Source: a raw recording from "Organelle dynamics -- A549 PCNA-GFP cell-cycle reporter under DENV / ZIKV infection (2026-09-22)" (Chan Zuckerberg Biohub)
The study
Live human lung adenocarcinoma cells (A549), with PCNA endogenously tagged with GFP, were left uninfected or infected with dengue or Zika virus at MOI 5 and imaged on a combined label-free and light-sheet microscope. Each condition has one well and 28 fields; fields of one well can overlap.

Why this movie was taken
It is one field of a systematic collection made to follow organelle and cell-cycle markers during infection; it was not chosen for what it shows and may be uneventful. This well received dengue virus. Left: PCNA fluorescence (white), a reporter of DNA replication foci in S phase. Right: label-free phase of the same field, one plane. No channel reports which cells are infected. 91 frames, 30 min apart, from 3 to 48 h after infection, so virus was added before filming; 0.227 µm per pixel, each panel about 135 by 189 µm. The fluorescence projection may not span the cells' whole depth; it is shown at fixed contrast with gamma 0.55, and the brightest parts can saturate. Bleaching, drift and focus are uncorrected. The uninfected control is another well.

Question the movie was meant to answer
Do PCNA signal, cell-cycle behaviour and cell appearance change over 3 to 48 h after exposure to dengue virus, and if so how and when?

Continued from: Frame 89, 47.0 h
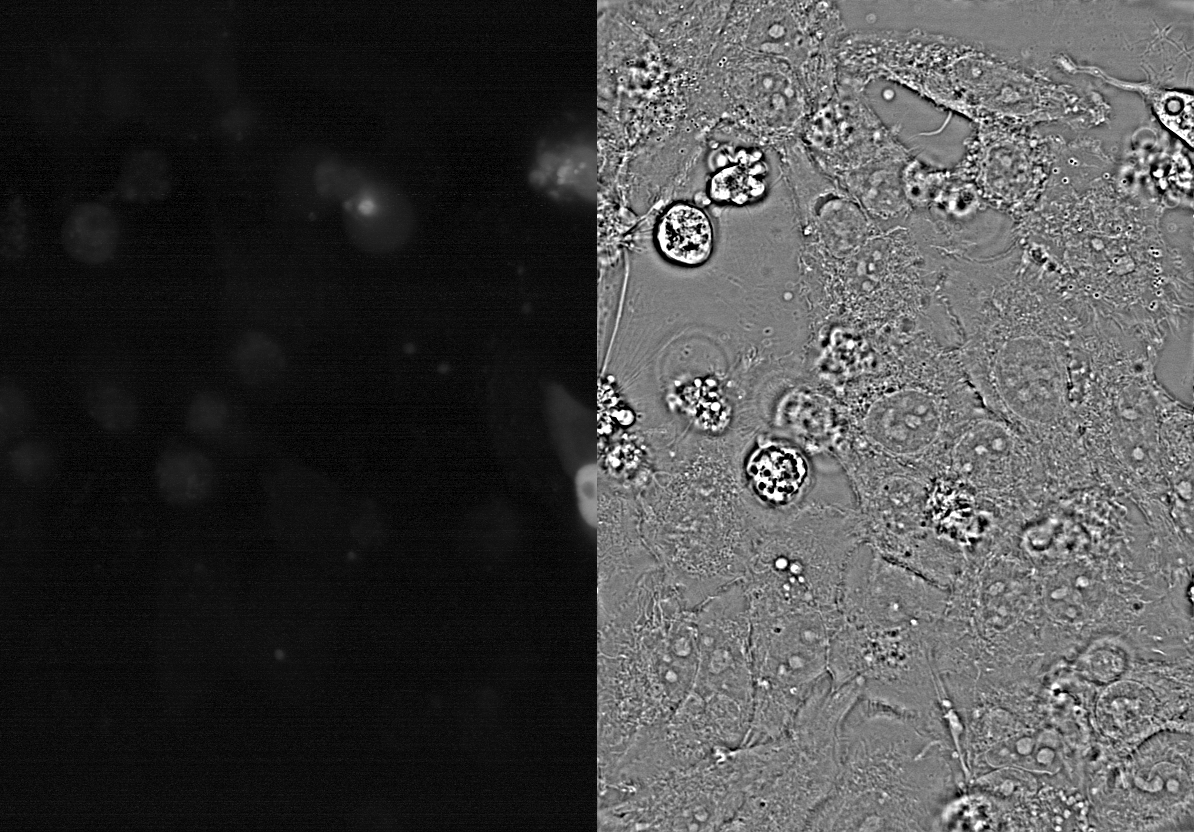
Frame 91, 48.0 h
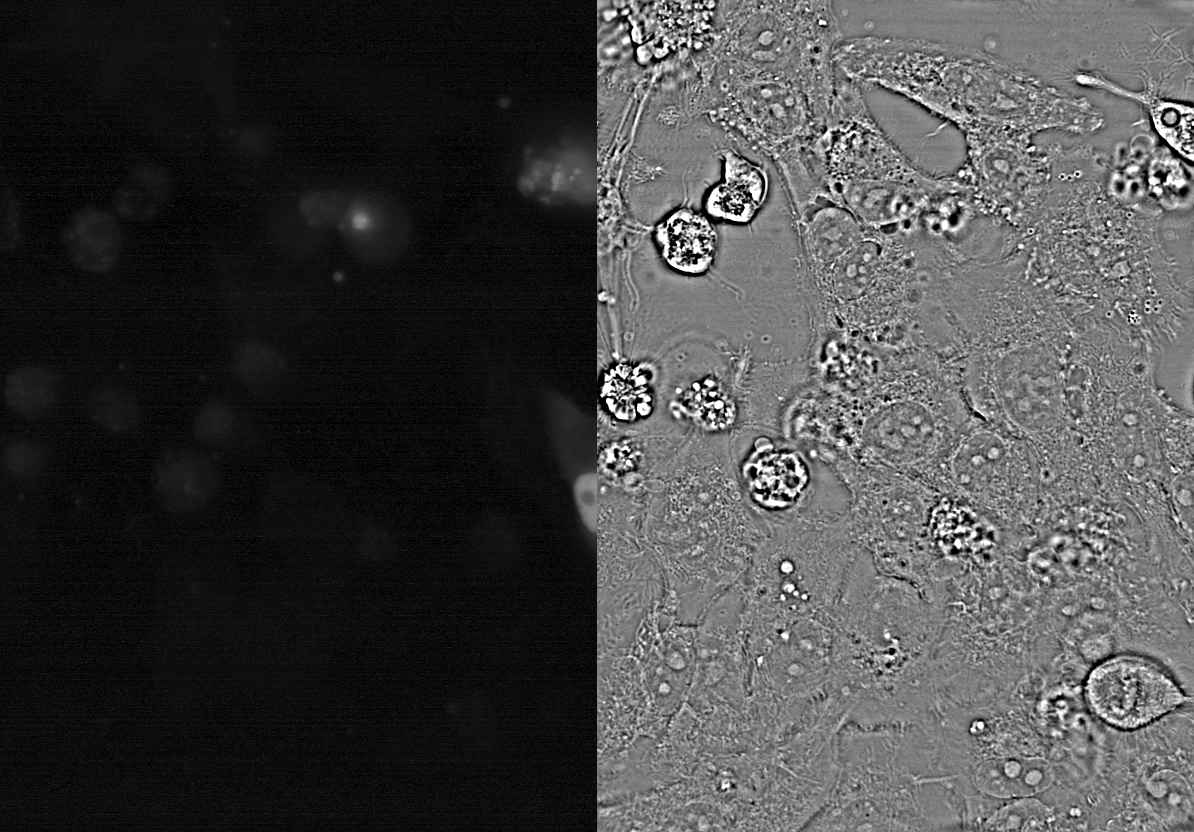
A cell at the lower right enters mitosis as filming ends, showing that the dengue-exposed sheet can still divide at 48 h. Spread around a visible nucleus with nucleoli at 47.0 h, it pulls in its margins by 47.5 h. By 48.0 h it is rounded, with a central chromosome bar that fits metaphase or perhaps very early anaphase. PCNA-GFP is undetectable in it.

The two refractile upper-left bodies stay compact three hours after they formed, one turning lobed and angular with thin processes as it loses blebs. The lower tagged sister passed through the same angular stage at 32.0 h before rounding off and lysing, so late apoptotic contraction is likelier than delayed respreading. Beside them, a granular corner cell thickens and retracts, leaving strands.

The older dying cells change little, and the right-edge tagged cell keeps smooth, nucleus-enriched PCNA without S-phase foci.

Overall, early S-phase entry and division proceed, while deaths accumulate after 24 h. Without an infection marker, dengue remains only a plausible cause.

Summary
PCNA is diffuse in G1 and G2, loads onto DNA as foci during S phase, and spreads through the cell at mitosis. Three bright tagged A549 cells showed parts of this cycle.
- First cell: already in S at 3 h, it finished by 14.5 h, was in metaphase at 16.5 h and divided by 17 h.
- Lobed-nucleus cell: it entered S at 4 h, finished by 20–20.5 h, then stayed in G2 about 14.5 h until it condensed at 35.5 h.
- Neighbour: it entered S at 11 h and died with its nucleus still mottled at 24.5–25 h.

The first cell's daughters regained nuclear PCNA slowly and weakly, then collapsed at about 27.5 and 30.5 h. Untagged cells divided throughout, using actomyosin-driven rounding and blebbing before respreading. A probable death appeared at the free edge at 20.5 h. Clear deaths accumulated after 24 h, including a left-hand cluster at 38–41 h. The sheet nearly closed over its substrate, then gaps reopened after about 43 h. Some dying cells ballooned and lost PCNA, fitting secondary necrosis. Much of the sheet survived, and one cell was in metaphase at 48 h.

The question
The movie answers this partly. It shows changes, but cannot assign them to dengue. S-phase entry (4.0 and 11.0 h), S-phase completion (14.5 and 20–20.5 h) and division (8.5–17 h) show no general early block. Later, two daughters fail to restore normal nuclear PCNA (17.5–27 h), one cell stalls in G2 (20.5–35 h), and tagged cells die (24.5–35.5 h). Cell appearance worsens from about 24 h, most clearly at 33.5, 41 and 48 h, yet divisions continue to the end.

Three uninfected fields point the same way: their sheets close and stay closed, only a few dead-looking remnants are visible near 48 h against about eight here, and bright tagged cells still cycle. A second dengue field also ends with several compact bodies and open gaps. But this is one well per condition, some tagged control cells also divide abnormally or fragment, and only three bright lineages were readable here, none of known infection status. Overall PCNA dimming reflects deaths and departures, and possibly bleaching. Dengue injury is plausible; a well effect or light stress is not excluded.

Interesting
1. PCNA barely re-concentrates in both daughters' nuclei before they die. Nucleus-to-cytoplasm ratio rises from about 0.65–0.8 at 18 h to about 1.15 and 1.7 at 27 h, though cell thickness affects it. In uninfected divisions I checked, PCNA is clearly nuclear within about an hour, at ratios of 2 or more. Dengue NS3 protease is reported to degrade nucleoporins in Huh-7 cells, with losses at 24 h [PMC7354628], so impaired import is possible; cytoplasmic retention or inherited damage is too. I am confident of the distribution, not the cause. Test it with an independent import reporter, a nuclear-envelope marker and NS3 or E staining.

2. All three central bright lineages die while many dim or untagged neighbours survive. Chance infection, shared ancestry, or tag and light toxicity could explain this. Toxicity alone looks weaker, since equally bright cells in uninfected fields were still cycling at 48 h and a tagged cell at the right edge here survives. Compare survival against GFP level across all fields, with varied light dose, and stain for infection at the end.

3. Rings of vacuole-like spaces form around nuclei and usually clear within hours (26–29 h, then at the left and centre from 29.5 h). One heavily vacuolated cell instead contracted at 36 h and probably died, so clearing is common but not assured. They might be swollen endosomes, macropinosomes or ER. Uninfected cells also carry round droplets, so any viral link is open. Test with dextran uptake and live ER and LAMP1 markers, plus PIKfyve or macropinocytosis inhibitors, in infected and control wells.

